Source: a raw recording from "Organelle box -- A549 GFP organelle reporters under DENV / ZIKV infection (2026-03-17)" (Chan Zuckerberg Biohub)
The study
Live human lung adenocarcinoma A549 cells, each well carrying one GFP-tagged marker, were imaged in 3D every 6 hours on a spinning-disk confocal, either uninfected or with Dengue or Zika virus. The collection pairs organelle reporters with label-free images. With this marker, 17 uninfected fields (wells A4, B4) and 9 Dengue fields (well C4) were filmed.

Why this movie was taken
It is one uninfected control field, well A4, not chosen for what it shows. Left: GFP-tagged SLC3A2, a plasma membrane marker, as a maximum projection that may not span the cells' whole depth, reduced in size, gamma 0.7; the brightest parts can saturate. Right: one plane of label-free phase reconstructed from brightfield. There are only 5 frames, at 0, 6, 12, 18 and 24 h after the first; cells can move, divide or detach unseen between them. Scale 0.353 µm per pixel; no scale bar or clock is visible in the frames supplied. Contrast is fixed, with no correction for bleaching, drift or focus. Virtual-stain channels are not shown. Fields of one well may overlap and are not independent replicates.

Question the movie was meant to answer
Without virus, how do the cells' number, shape and arrangement and the SLC3A2 signal compare across 24 h, as a baseline for infected wells?

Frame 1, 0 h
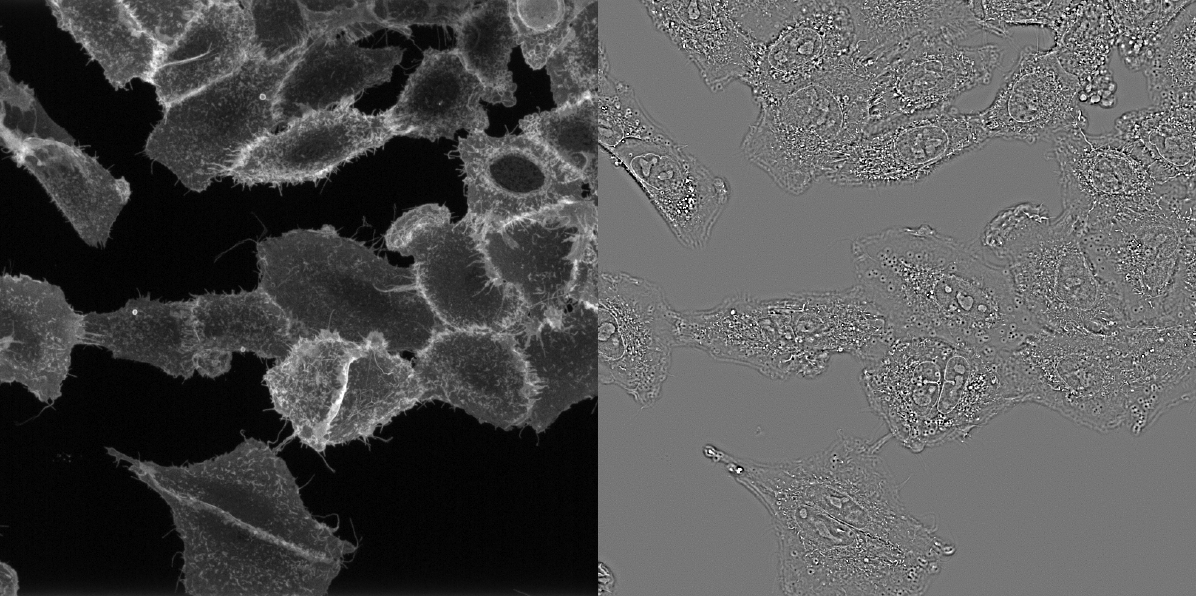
SLC3A2 (CD98hc) is a single-pass membrane glycoprotein that pairs with light-chain transporters such as LAT1 and xCT, bringing them to the cell surface to exchange amino acids; in other work it also binds integrin β tails and supports adhesive signalling. Its GFP tag therefore outlines the plasma membrane of these A549 cells, while phase shows their nuclei, nucleoli and granular cytoplasm. The experiment asks how far uninfected cells change through growth, division and migration in 24 h, the baseline against which Dengue effects can be judged.

At the start the cells are subconfluent, well spread and mostly joined in epithelial islands and chains, with bare substrate still available. SLC3A2 marks short microvillus-like projections on their surfaces and fine filopodia or retraction fibres at free edges, and it is brighter where neighbours meet, probably because two membranes overlap or stand upright there. One compact, bright pair shares a straight, intense border with a nucleus on either side, so they may be recent daughters, though no division was seen. The flatter pair below shares a long seam and ends in a thin tail. Dark ovals over some nuclei probably mean the projection misses the upper membrane, so brightness partly reflects cell height. Most cells look healthy; one blebby cluster in the upper island may be a stressed or dying cell.

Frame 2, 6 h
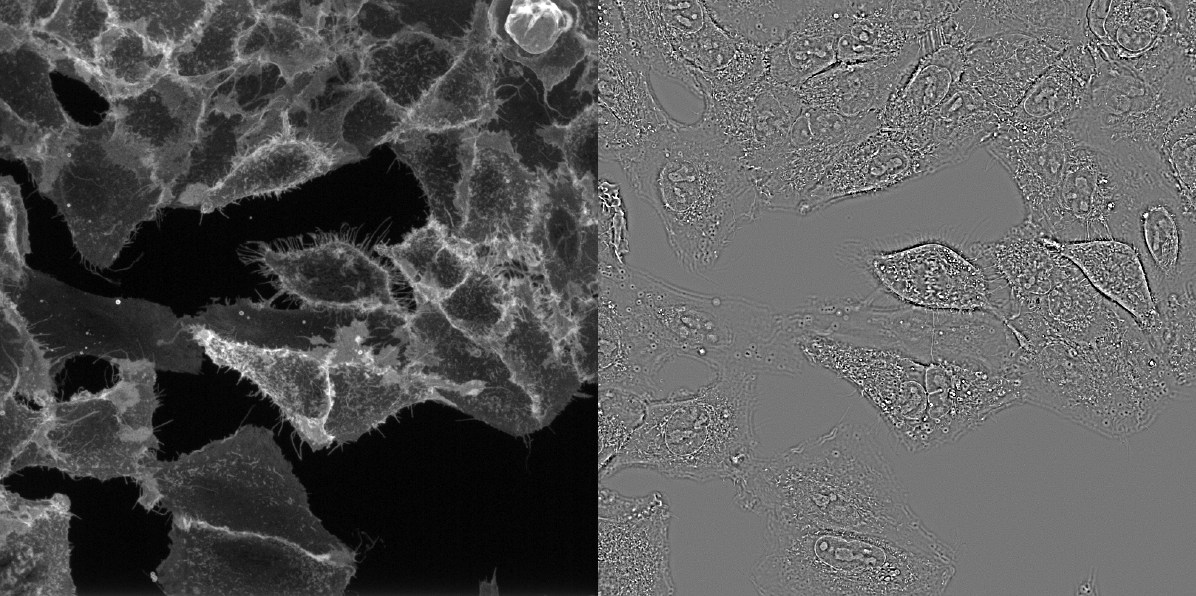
The uninfected cells are filling space and at least one is probably dividing: bare substrate falls from about 40% to 25% of the field as the upper island crowds and new cells occupy the once-empty lower left. Between the islands, a compact, phase-dense cell fringed with long SLC3A2-marked fibres shows no nuclear outline or nucleoli, unlike its neighbours, but a dense band across its middle. This fits a metaphase plate, and in other cells entry into mitosis rounds the body and leaves retraction fibres [PMC9106588]. Division therefore probably adds to the cells arriving from outside the field.

The bright pair keeps its shared border while stretching into a wedge, and the flatter pair stays joined as its thin tail disappears, so these contacts outlast considerable changes in shape.

The chain that already linked the islands now consists of very thin cells with fainter, nearly smooth SLC3A2 signal where dotted projections stood at 0 h. They are probably strongly spread, with less folded membrane per area, although lower expression or replacement by other cells is possible. Brighter flat patches at the lower-left contacts fit overlapping lamellae.

The intensely labelled round cell at the upper right still has an outlined nucleus in phase, which argues against mitosis; a neighbour appears to cup it.

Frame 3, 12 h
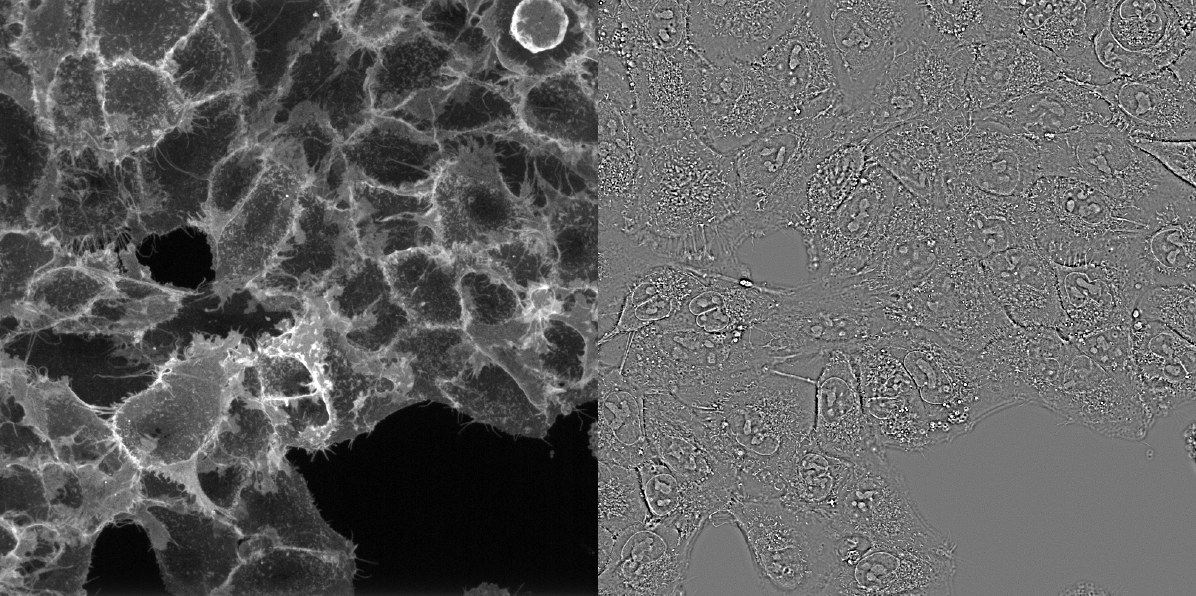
The uninfected cells are closing the gap between their islands: within 6 h most of it has become continuous epithelium, leaving a small opening fringed with fine fibres. Phase shows many more nuclei in the former gap and lower left, so cells have entered or divided there as well as spread. The free edge facing the large lower-right space has changed much less, so expansion is uneven.

At the bright pair's position, cells with the same vesicle-rich cytoplasm now show three nuclei, two of them facing each other across a new straight, SLC3A2-rich seam. One partner has probably divided, though the event fell between frames and a newcomer is possible. The probable metaphase cell of 6 h cannot be followed to identified daughters.

SLC3A2 outlines a denser network of contacts. Ruffled lamellae extend over the faint, thin bridging cells and brighten where membranes stack, which fits the overlap explanation. The typical signal over cell-covered area is about a quarter higher than at 6 h; stacking and taller cells could give this, so it does not show higher expression.

The round, bright cell at the upper right, if the same one, is not in mitosis, for its nucleus and nucleoli are clear. It sits in a ring inside a neighbour whose nucleus appears squeezed toward the edge. That resembles a cell-in-cell structure, in which outer nuclei are typically crescent-shaped [PMC10907354].

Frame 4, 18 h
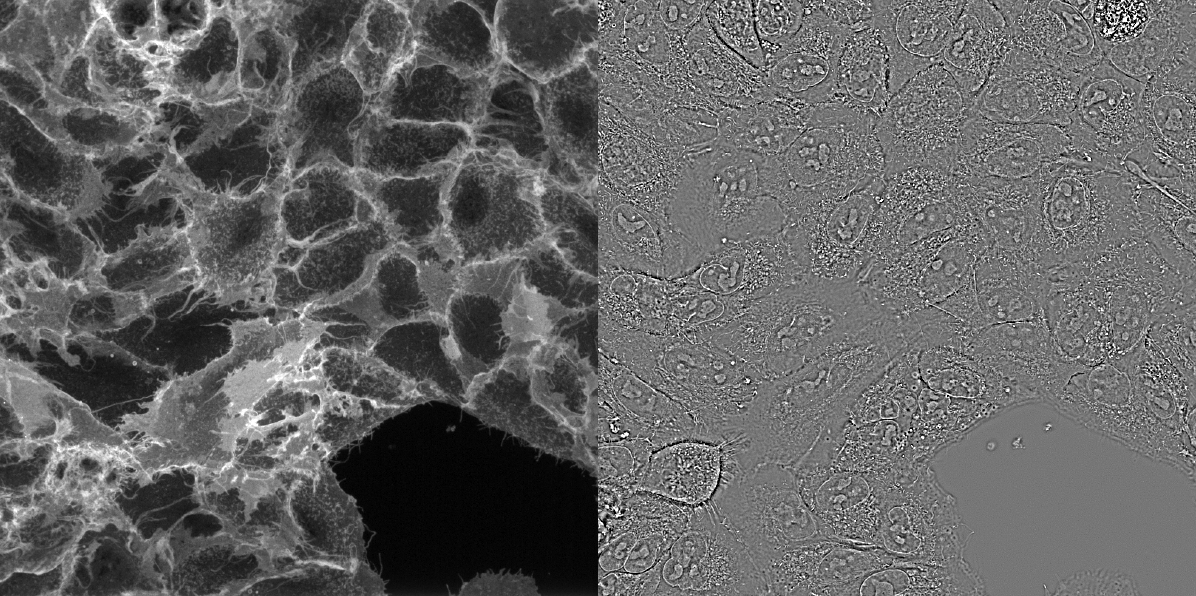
The uninfected cells have completed closure of the small opening between the islands and the gap at the lower left, and edges of the large lower-right space have now advanced, shrinking its visible area by about a fifth. The closed areas contain overlapping lamellae and long fibres, so spreading and crawling probably sealed them, with division supplying some of the cells.

At upper right, cells form a more cobblestone-like sheet, with broad SLC3A2-rich borders around dim centres. Crowding may be making the cells taller, but a focal shift could give the same look. The thin bridging area remains faint, yet phase shows nuclei there, so it is still cell-covered. Beside it, sharply bounded bright sheets lie over neighbours, again fitting stacked membrane.

At lower left, one cell has contracted, with radial fibres and lacy, SLC3A2-rich folds. It lacks the nuclear outline and nucleoli of its neighbours and holds a loose dense cluster at its centre, so early mitosis is the likeliest reading, though detachment or stress remain possible.

The bright round cell at upper right has lost its SLC3A2 shell. A strongly granular body of similar size, about 19 µm across, now lies at nearly the same place without a visible nucleus. It is probably the same cell dead and breaking down, perhaps inside its host, but the link across 6 h is not certain.

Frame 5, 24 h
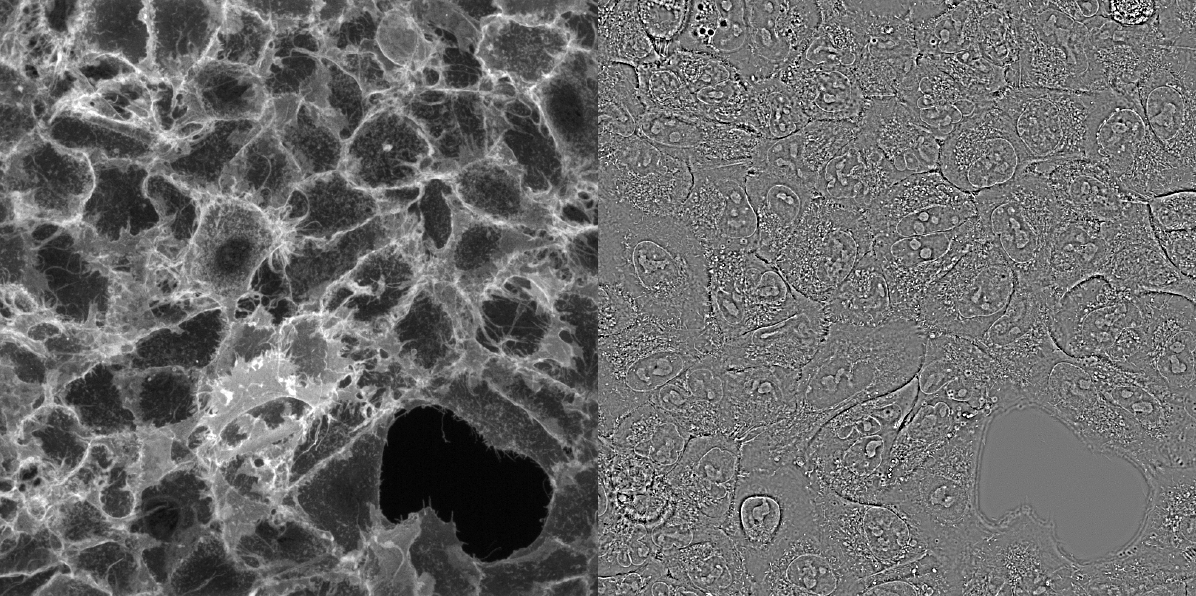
The uninfected cells are closing their last large space: over 6 h its visible area has shrunk to under half and become fully ringed, largely because cells have moved in from below and the right. A lamella with spiky protrusions extends into it from below, which fits crawling. Elsewhere the rim is mostly smooth and concave, so a tensed actin cable may also help, as at concave edges of other epithelia [PMC12527913], but actin is not labelled.

Behind this edge, the formerly faint bridging area now holds smaller polygonal cells with dotted SLC3A2 projections and clear borders. Its thinness was therefore probably a temporary spread state, although incoming cells could have replaced the originals. The bright overlapping sheets persist as a broad, comb-edged plate with intense patches, probably folds or ruffles.

The contracted lower-left cell is no longer recognisable, so the outcome of its probable mitosis stays open. Nearby, a small compact cell with a clear nucleus lies within a flat neighbour's territory and is unusually dim in SLC3A2; it may be beneath or inside that neighbour.

Across 24 h, the baseline is a shift from islands to a crowded sheet covering about 96% of the field, with SLC3A2 still at the surface and brightest at contacts and overlaps. Probable mitoses at 6 and 18 h show that division contributes. Nuclei more than double, whereas A549 populations take about a day to double once [PMC7781920], so immigration probably contributes too.

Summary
SLC3A2 (CD98hc) carries amino-acid transporters to the cell surface, so its GFP tag shows how these uninfected A549 cells arrange their plasma membrane as they colonise free substrate. At 0 h they form loose islands and chains of spread cells bearing short surface projections and, at free edges, filopodia or retraction fibres, and about 40% of the field is bare. By 6 h new cells occupy the lower left, the chain between islands has become very thin and smooth, and one compact cell there is probably in metaphase. By 12 h the islands have largely merged, and by 18 h the small remaining opening and the lower-left gap are closed while another cell is probably entering mitosis. The last large space is fully ringed at 24 h and under half its visible 18 h size; only about 4% of the field is then bare.

Crawling and spreading probably drive closure, while division and immigration supply cells. As space runs out, cells become smaller and polygonal. SLC3A2 stays at the surface but concentrates at contacts and overlapping lamellae, probably because membranes stack or stand upright there.

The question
The movie answers this partly. Cell number clearly rises: by eye, nuclei in phase go from roughly two dozen at 0 h to more than sixty at 24 h. A549 populations double in about 24 h [PMC7781920], so division alone probably does not account for this, although nuclei hidden at 0 h make the count rough. Shape and arrangement change from spread islands (0 h) through merging groups (6 to 12 h) to a crowded, nearly confluent sheet (18 to 24 h). Two other uninfected fields fill in the same direction, with bare area falling from 54 to 16% and from 52 to 10%.

SLC3A2 shows no loss from the surface. Its typical signal over cell-covered area rises by about 60% here, and by about 10 and 40% in those two fields, while its brightest pattern becomes a network of borders and overlaps. Whether expression per cell changes is unresolved, because height, focus, overlap and saturation affect the projection. Probable mitotic cells are seen, but no cell is followed through division. Infected wells should therefore be compared at matched local density.

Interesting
1. Cells seem to crawl over neighbours: bright, sharp-edged sheets lie across other cells at 12, 18 and 24 h. This could mean weak contact inhibition. Overlap is likely; which cell lies on top is unknown. Mixing tagged with untagged cells and viewing z-sections would test it.

2. A round, SLC3A2-rich cell with an intact nucleus sits at the upper right at 6 and 12 h, ringed by a neighbour whose nucleus appears pushed aside; at 18 h a granular body of the same size, without a visible nucleus or bright shell, lies at nearly the same place. This resembles a cell-in-cell structure whose inner cell dies; in other epithelial cells, internalised cells pass through vacuole acidification, death and degradation [PMC7822940]. Confidence is moderate for cell-in-cell and low for its fate, since identity between frames is uncertain. Frequent 3D imaging with LAMP1 and a death dye would distinguish engulfment from attachment.

3. The chain between the islands carries dotted projections at 0 h, is fainter and nearly smooth at 6 h, is still faint at 18 h, and holds cells with dotted projections again at 24 h. Spreading may use up membrane stored in projections, with crowding restoring it. Confidence is moderate for the state, low for the same cells changing. Tracking every few minutes with a second membrane dye, or seeding on micropatterns of different areas, would separate shape from expression.

